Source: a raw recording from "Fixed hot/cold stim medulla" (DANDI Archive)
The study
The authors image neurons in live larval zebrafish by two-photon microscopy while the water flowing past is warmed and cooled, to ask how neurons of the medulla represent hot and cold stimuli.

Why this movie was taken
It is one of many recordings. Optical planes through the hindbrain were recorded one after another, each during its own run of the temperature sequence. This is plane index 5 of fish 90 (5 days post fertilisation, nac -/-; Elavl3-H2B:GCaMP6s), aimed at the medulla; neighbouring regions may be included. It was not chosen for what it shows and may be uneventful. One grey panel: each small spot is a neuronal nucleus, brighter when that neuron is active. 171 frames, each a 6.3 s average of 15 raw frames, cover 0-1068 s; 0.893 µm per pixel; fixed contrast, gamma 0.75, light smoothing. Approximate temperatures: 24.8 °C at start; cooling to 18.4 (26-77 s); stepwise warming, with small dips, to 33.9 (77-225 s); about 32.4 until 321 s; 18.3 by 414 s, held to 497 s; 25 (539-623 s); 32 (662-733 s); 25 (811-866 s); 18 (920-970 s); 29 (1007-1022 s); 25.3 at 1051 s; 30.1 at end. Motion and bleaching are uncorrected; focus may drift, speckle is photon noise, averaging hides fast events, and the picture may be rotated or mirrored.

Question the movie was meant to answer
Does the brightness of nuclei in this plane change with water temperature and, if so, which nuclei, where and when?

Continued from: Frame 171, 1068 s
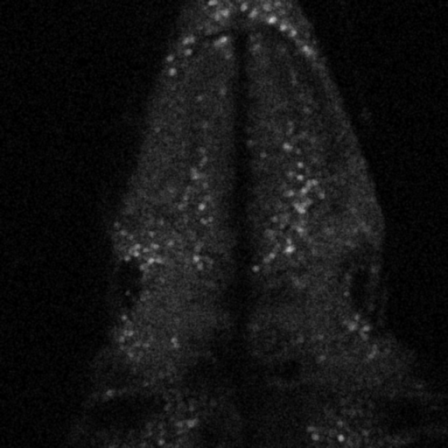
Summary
Hindbrain circuits turn thermal input from sensory neurons into motor and autonomic commands; nuclear GCaMP6s reports their slower, sustained calcium changes. Four patterns recur here. Neurons beside both lateral pockets brighten in deep cold (44-87 s, 402-508 s and 880-980 s), persist through steady cold with some turnover, and fade on rewarming. Cooling from 32 to 25 °C recruits no such groups, so absolute cold, or cooling within a cold range, fits better than falling temperature alone. Neurons crowding the narrow end are also brighter in cold and dim in place by about 25-30% on each rewarming.

Neurons in the midline-flanking columns brighten with heating (from 163, 660 and 1011 s). They stay active throughout the first warm hold and even as the water cools to 19 °C, but fade by 829 s during cooling to 25 °C after the second. Large broad-end neurons give the strongest signal: they rise late in a warm hold, peak during or just after cooling (402 and 829 s), then fade. Sensory drive and provoked swimming cannot be separated, and depth shifts contribute, especially in strong heat.

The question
Yes for populations, partly for single nuclei. Pocket groups are prominent in cold (69, 459 and 930 s) and largely absent in the 25 °C hold at 552-620 s. About six in ten nuclei bright there at 930 s are found again at 69 and 459 s, against under one in ten by chance. The columns are fullest at 226-408 and 660-741 s, with closely matching patterns in the two heatings, and pocket-margin neurons also brighten in heat (220, 691 and 1030 s). Narrow-end nuclei tend to dim as temperature rises. Broad-end neurons depend on thermal history, not present temperature alone. In another fish, medulla neurons also peaked at the end of all three coolings, supporting the cold response. Heat changes the cells in view, so heat-responsive nuclei are less secure than cold-responsive ones. Absolute temperature, its rate of change and swimming are not fully separated.

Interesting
1. A delayed broad-end response. These neurons brighten after two or three minutes of warmth and peak in the cooling that follows (402 and 829 s), but respond little to the first and third coolings. Nearly nine in ten nuclei bright at 358 s are found at 823 s, and another plane of this fish shows similar peaks in a separate run. They may integrate past heat or signal relief from it. Moderate confidence, because repeatable depth movement could do the same; warm holds of varied length, with a stable red nuclear marker and volumetric imaging, would test it.

2. Cold-linked narrow-end neurons. They dim in place when the water leaves the cold (69-113, 508-540 and 980-1005 s), while nearby tissue background changes much less. Moderate confidence for the change, lower for firing as its cause, because the indicator itself brightens in cold; a calcium-insensitive nuclear marker would test it.

3. History-dependent columns. They are still bright near 20 °C at 402 s, yet dim at 25 °C by 829 s and stay bright near 26 °C at 1055 s. Firing may outlast heat by amounts set by recent temperature or swimming. Low to moderate confidence; repeated identical steps in randomised order, with tail recording or paralysis, would test it.

